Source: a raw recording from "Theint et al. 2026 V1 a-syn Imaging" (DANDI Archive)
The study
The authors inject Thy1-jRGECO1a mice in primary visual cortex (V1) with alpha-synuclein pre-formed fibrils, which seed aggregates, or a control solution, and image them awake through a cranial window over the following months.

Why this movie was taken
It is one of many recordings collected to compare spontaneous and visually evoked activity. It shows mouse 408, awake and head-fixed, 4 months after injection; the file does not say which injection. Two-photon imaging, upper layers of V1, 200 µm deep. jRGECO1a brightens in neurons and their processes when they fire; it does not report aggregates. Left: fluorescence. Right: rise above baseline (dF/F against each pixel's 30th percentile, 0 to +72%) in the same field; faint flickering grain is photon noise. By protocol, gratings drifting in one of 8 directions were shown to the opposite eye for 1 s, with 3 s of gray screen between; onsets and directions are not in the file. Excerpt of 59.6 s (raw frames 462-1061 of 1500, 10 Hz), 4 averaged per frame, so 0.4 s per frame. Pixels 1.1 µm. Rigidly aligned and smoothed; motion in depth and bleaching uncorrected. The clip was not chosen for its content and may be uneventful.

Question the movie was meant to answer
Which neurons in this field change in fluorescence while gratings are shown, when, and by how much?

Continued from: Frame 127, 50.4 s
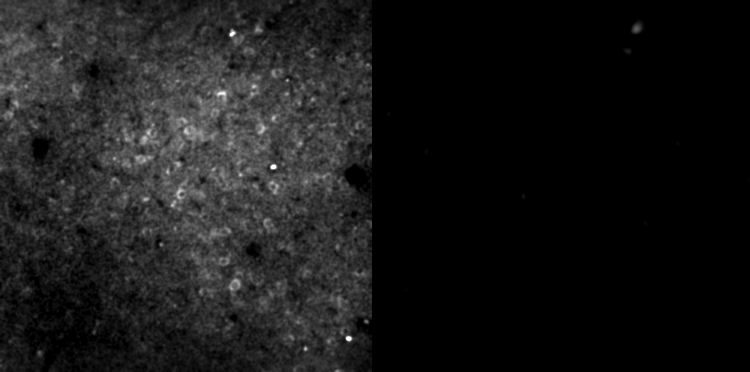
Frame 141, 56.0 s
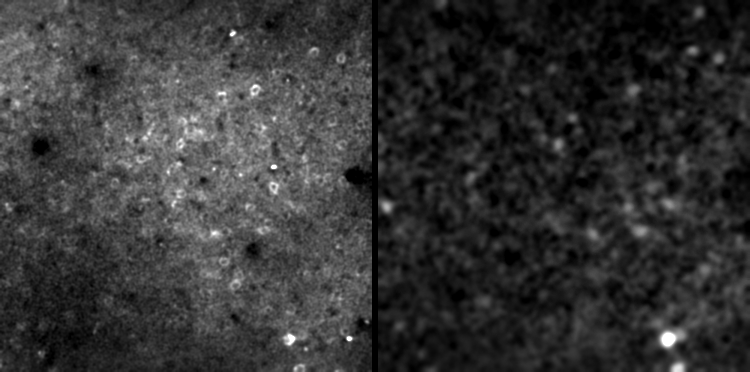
The cortex leaves its quiet state for another shared surge, falls silent, then enters a new one, and the same pyramidal cell near the lower-right edge leads both. That cell rises at 50.8 s and stays about 100% above its surroundings at 51.2-51.6 s as neuropil lifts unevenly, mainly at the lower left. It is still strong at 52.0 s and weak by 52.4 s. A rise lasting over a second suggests sustained spiking for about the length of a grating. It flares again at 55.6-56.0 s with the next surge, 4.0-4.4 s later, and fired at 7.6-8.0 s too, so it is probably driven by the gratings.

As the neuropil fades at 53.2 s, other cells take over: a pair below the centre and the lower-left cell. The pair's left member is the ring below the centre, raised from 52.8 to 53.6 s, 16.0 s after its response at 36.8 s; its partner flares to nearly 80% at 53.2 s. The lower-left cell peaks at 53.2 s, 4.0 s after its last peak. These cells again answer late in the cycle, while the lower-right edge cell answers early.

Shared signal is at baseline by 54.4 s. Both surges, starting at 50.8-51.2 and 55.2 s, fit the 4 s cycle, since earlier ones also began near 3.2 and 7.2 s.

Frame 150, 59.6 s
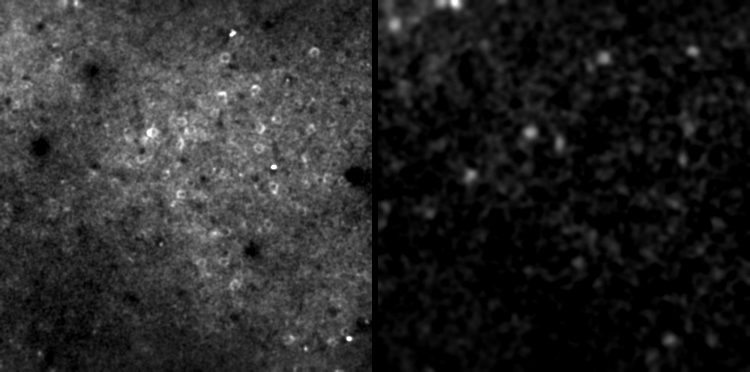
The last large surge ends, and the cortex finishes nearly quiet with a few pyramidal cells brightening in turn. Neuropil peaks at 56.4-56.8 s at about 12%, strongest in the lower right, where the cell near the edge has lost most of its flare by 56.8 s. A ring just above it then flares to nearly 70%, holds through 57.2 s and is weaker at 57.6 s, after the neuropil has collapsed. It did this at 12.8, 24.8 and 44.8 s, so its four responses are 12.0, 20.0 and 12.0 s apart, all whole grating cycles. The lower-left cell peaks at 57.2 s, 4.0 s after its last peak.

At 58.0 s a group on the right flares for one frame while the neuropil is low: the cell beside the vessel, the bright ring above it and one in the lower right. The first two also rose together at 38.0 s, 20.0 s earlier, so that off-cycle rise too may belong to a particular grating.

At 59.2 s a ring just above and left of the centre brightens and the lower-right edge cell rises again; both are weaker by 59.6 s, when another cell left of and above the centre rises.

Over the minute, single cells rose by 50-115% while neuropil rose by 15% at most. Repeats at whole multiples of 4 s, cell by cell, make grating responses the best explanation, though without stimulus times the preferred directions stay unknown.

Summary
In layer 2/3, pyramidal cells that spike admit calcium and jRGECO1a brightens, then loses half its signal in under 0.2 s in visual cortex of these mice [PMC6181368]; the haze between them reports shared activity in dendrites and axons. Over this minute the cortex swung between near silence (for example about 11.2, 18.8, 22.4, 26.8, 34.8-35.2, 42.8, 50.4 and 54.4 s) and shared surges of up to 15%. The surges follow a 4.0 s rhythm, the period of the gratings, which carries about a third of the variance of the shared signal, well above chance; averaged over the 15 cycles the swing is about 12%. Two other grating recordings of this mouse show the same rhythm, and a spontaneous recording of another mouse does not. In each cycle a few cells rose far above the neuropil and the active set changed within about a second. Many cells came back after whole multiples of 4 s, some early with the neuropil, others about a second later when it was falling. Not everything follows the cycle: broad rises at 18.0 and 25.2-26.0 s fall outside its usual peak, so arousal or spontaneous activity probably adds to it. Vessels and unlabelled gaps kept their outlines, so depth movement contributed little. The shared signal declined slightly, by 2-3 points, over the minute.

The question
Largely answered, short of direction. Individual cells change in step with the 4 s grating cycle: in a strict test 19 of 86 active cells were locked to it, against none of 69 in the spontaneous recording. The clearest, with rises over their surroundings, are the lower-left cell (about 50-100% in most cycles, peaking at 1.2, 5.2, 13.2, 17.2, 25.2, 29.2, 37.2, 41.2, 49.2, 53.2 and 57.2 s), the ring below the centre (30-60%, from 0.8, 4.8, 20.8, 32.8, 36.8 and 52.8 s), the small cell below the centre (70-80%, from 8.8, 28.8 and 40.8 s), the lower-right ring (45-70%, from 12.8, 24.8, 44.8 and 56.8 s), the cell left of and above the centre (40-65%, at 2.8, 18.4, 26.4 and 30.4 s), the cell left of and below the centre (50-90%, at 3.2, 6.8-7.6, 19.6 and 31.2 s) and the lower-right edge cell (70-115%, at 7.6-8.0, 44.4, 51.2 and 55.6 s). The flares at 7.6 and 31.2-31.6 s above and right of the centre are one cell; the flare there at 24.0 s is another. Onset times and directions are missing, so latency and tuning cannot be measured, and stimulus-linked arousal is not separated from vision.

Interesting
1. Different cells hold different places in the cycle. The lower-left cell, the ring and small cell below the centre and the lower-right ring rise about 1-1.5 s after the neuropil starts to climb, often as it falls. They may answer the end of a grating, or integrate slowly. High confidence in the timing, low in the cause. Record stimulus times and vary grating length: offset cells should follow the end.

2. The lower-right ring repeats at intervals of 12.0, 20.0 and 12.0 s and the small cell at 20.0 and 12.0 s, while the lower-left cell answers 11 of 15 cycles. The first two behave like tuned cells meeting their preferred directions, the last like a broadly tuned one. Moderate confidence. Align all trials to direction and fit tuning curves.

3. Several very bright compact spots kept their place and showed little rise of their own. jRGECO1a is known to accumulate in lysosomes as bright, unresponsive spots [PMC4846379], which is the likeliest identity, though lipofuscin or unhealthy filled cells are possible. I am confident they stayed steady, less so of what they are. Later lysosomal staining and emission spectra would tell.

